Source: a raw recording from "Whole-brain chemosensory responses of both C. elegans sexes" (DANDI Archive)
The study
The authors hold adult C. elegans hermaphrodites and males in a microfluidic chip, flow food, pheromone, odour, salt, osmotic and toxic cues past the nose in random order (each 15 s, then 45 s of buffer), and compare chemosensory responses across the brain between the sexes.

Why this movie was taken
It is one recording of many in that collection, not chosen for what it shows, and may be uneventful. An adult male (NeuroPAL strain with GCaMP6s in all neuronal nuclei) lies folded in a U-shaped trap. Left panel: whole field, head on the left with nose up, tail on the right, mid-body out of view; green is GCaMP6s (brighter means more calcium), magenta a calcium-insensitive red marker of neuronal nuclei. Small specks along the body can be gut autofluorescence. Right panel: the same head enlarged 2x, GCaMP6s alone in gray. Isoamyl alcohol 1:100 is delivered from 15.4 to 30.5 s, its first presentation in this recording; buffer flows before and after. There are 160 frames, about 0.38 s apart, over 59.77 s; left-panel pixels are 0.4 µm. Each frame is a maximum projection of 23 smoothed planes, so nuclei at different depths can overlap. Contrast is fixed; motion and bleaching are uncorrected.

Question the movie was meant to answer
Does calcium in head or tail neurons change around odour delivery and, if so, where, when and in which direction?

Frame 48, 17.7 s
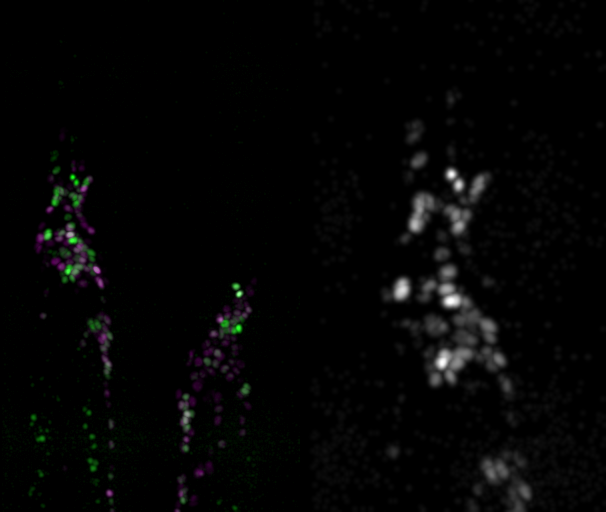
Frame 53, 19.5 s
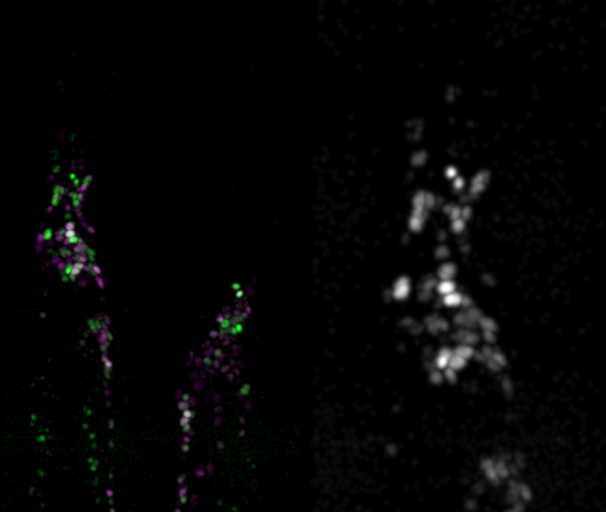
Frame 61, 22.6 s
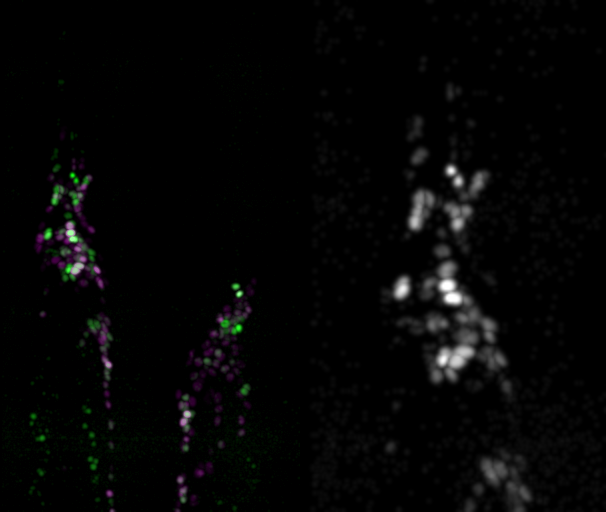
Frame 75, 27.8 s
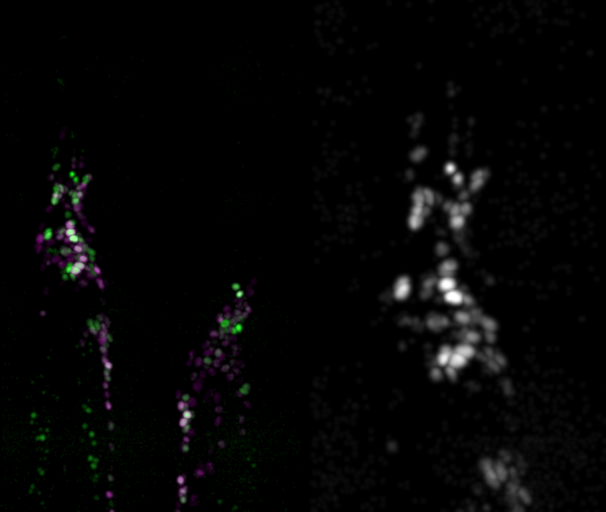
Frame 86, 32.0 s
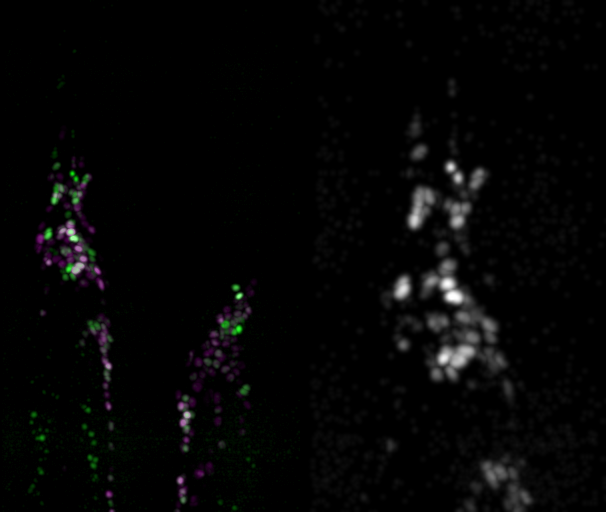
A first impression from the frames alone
Head and tail nuclei turn on almost together about 2 s into odour and stay on until removal. Seen: both nuclei leave baseline within about a second of each other (about 17 to 17.7 s), hold high calcium through odour and fall from about 31 s. The odour was delivered to the nose, so a tail rise this early suggests a long-range command interneuron or gap-junction-coupled unit rather than local tail chemosensation. Known from other work: reversal command cells such as AVA contact motor neurons along the whole cord, and 1% isoamyl alcohol excites the nociceptor ASH. Inference: the male may enter a sustained avoidance or backward state. A coincident spontaneous state switch, or a response to the flow switch, remains possible with one trial.

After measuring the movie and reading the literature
Head and tail neurons switch on together during odour
In one male worm, head, nerve-cord and tail-end neurons switched on together about one second after an odour valve opened, but much of the brain was already drifting before the odour and the same joint switch occurs without odour in other worms, so it is most likely the ordinary backing-up command, possibly hastened by the odour.

First, what counts against the finding. The tests that would settle it, later isoamyl alcohol trials in this worm, NeuroPAL identities and a male buffer control, could not be run. Twelve of 18 falling head-side cells had already begun to fall before the odour. The turn-on from rest is absent in the other three isoamyl alcohol worms.

The observation itself is real. The named head and tail nuclei leave baseline in the same frame, 16.54 s, 1.1 s after the valve event, in 9 of 9 analysis settings, and decline from about 30 s. Twelve of 119 regions start between 16 and 17.5 s: 8 head, 1 anterior cord, 3 tail. By 20-30 s, 13 of 41 head, 6 of 18 cord and 5 of 60 tail regions are raised, so only a small part of the tail takes part. Cord risers lie near fallers. Motion is about 1 px. Projection can merge neighbouring nuclei but cannot produce matched onsets in separate body regions.

A display caution applies to 6 of 6 movies: the magenta channel labelled calcium-insensitive carries the larger calcium signal, and green follows at about a tenth of it. The labels are swapped or GCaMP is in both; the metadata do not say. Green alone suggests a false 1.4 s tail delay. Red-green ratios should not be trusted here.

A detector that requires at least three head and two tail regions rising together found 8 episodes in 3 of 6 movies. One, in the salt male, came more than 20 s after salt ended. Another isoamyl alcohol male entered the joint state before odour, then added a further head-and-tail rise as odour arrived, a partial repeat. The remaining two isoamyl alcohol worms and the buffer control had none, although the control's slow tail rise was missed.

The best account is a reversal-command state, about 75%: AVA-like cells recruiting A-class motor neurons, whose wiring is known. Identities, synaptic drive and backing are inferred, not seen. That odour triggered or hastened it is about 55%. One per cent isoamyl alcohol excites the nociceptor ASH, and an ASH-sensed cue drives AVA, so it is plausible; a spontaneous switch already under way is about 40%.

The nearest paper opened, PMC13661047, already describes long AVA-cluster states weakly tied to nose stimuli. What remains new is one simultaneous head, cord and tail view in a male during this odour. The source paper could not be read. I score it as an ordinary motor-command state seen from head to tail, with a channel-label problem that needs attention first.

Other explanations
1) Spontaneous state switch already under way, coincident with odour (about 40%): for, the drift from 10 s in 12 of 18 head-side fallers and joint switches without stimulus change in two other worms; against, the named pair stay at baseline until 16.5 s, and the state ends near removal.
2) Valve or flow response (about 5%): no joint episode in the one buffer control, but that is a hermaphrodite and its head had switched before the valve, so this is weak evidence.
3) Head nucleus is a sensory ON cell rather than command cell (about 20% for this nucleus): similar box-shaped head ON cells appear in other isoamyl worms, e.g. (223,389) in rec_16066981; nuclei at (226,70) and (233,70) are only 7 px apart and may mix.
4) Local tail chemosensation (under 5%): the cells lie in the cord chain about 50 µm from the tail tip and co-vary with anterior cord cells.
5) Motion, focus, projection or excerpting (under 3%): motion is about 1 px and neighbours change with opposite sign. Maximum projection can merge cells at different depths, so amplitudes and identities are uncertain, but it cannot create matched onsets 50-100 µm apart. Volume timing limits lag to about 0.4 s; the 60 s excerpt centred on the stimulus hides the longer spontaneous rhythm and so flatters the odour reading.

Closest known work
Nearest: PMC13661047 (opened, passages): NeuroPAL-GCaMP6s head recordings with nose stimuli. Same: long-lasting AVA cluster, anticorrelated with RME, weakly correlated with stimulus onset, AVA-like traces also in buffer. Differs: head only, bacterial cues.
PMC5780044 (opened, passages): AVA runs along the cord, with chemical and electrical synapses to all A motor neurons; AVA stimulation drives backing. Differs: no odour and no head-tail whole-brain view in the passages read.
PMC8600271 (opened, passages): 1% but not 0.01% isoamyl alcohol excites ASH, latency 0.49 s; high doses repel. Differs: sensory cells only.
PMC7544903 (opened, passages): ASH-sensed glycerol at the nose depolarises AVA and cord neuron VD5. Differs: osmotic cue, electrophysiology.
PMC5364397 (not opened; abstract): AVA to A-motor-neuron gap junctions.
Left as new: only the simultaneous head, cord and tail view in a male during isoamyl alcohol, in one trial.

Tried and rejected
Head PC1 against tail PC1: slow drift and bleaching dominated the tail component (main r 0.55; r 0.97 in a movie with no joint switch), so not used. In the same test the best head-tail lag in the main movie was 4.5 s with weak correlation 0.23, which does not support tight coupling of the whole tail; only the chain cells do. Magenta off-times: clipped. Red/green motion correction: invalid because magenta reports calcium. (406,181) as a tail cell that leads or joins: two-step trace next to a brighter cell, so not relied on. The joint-rise detector finds the visible main event but misses the buffer control's slower tail rises; its zeros are not proof of absence.

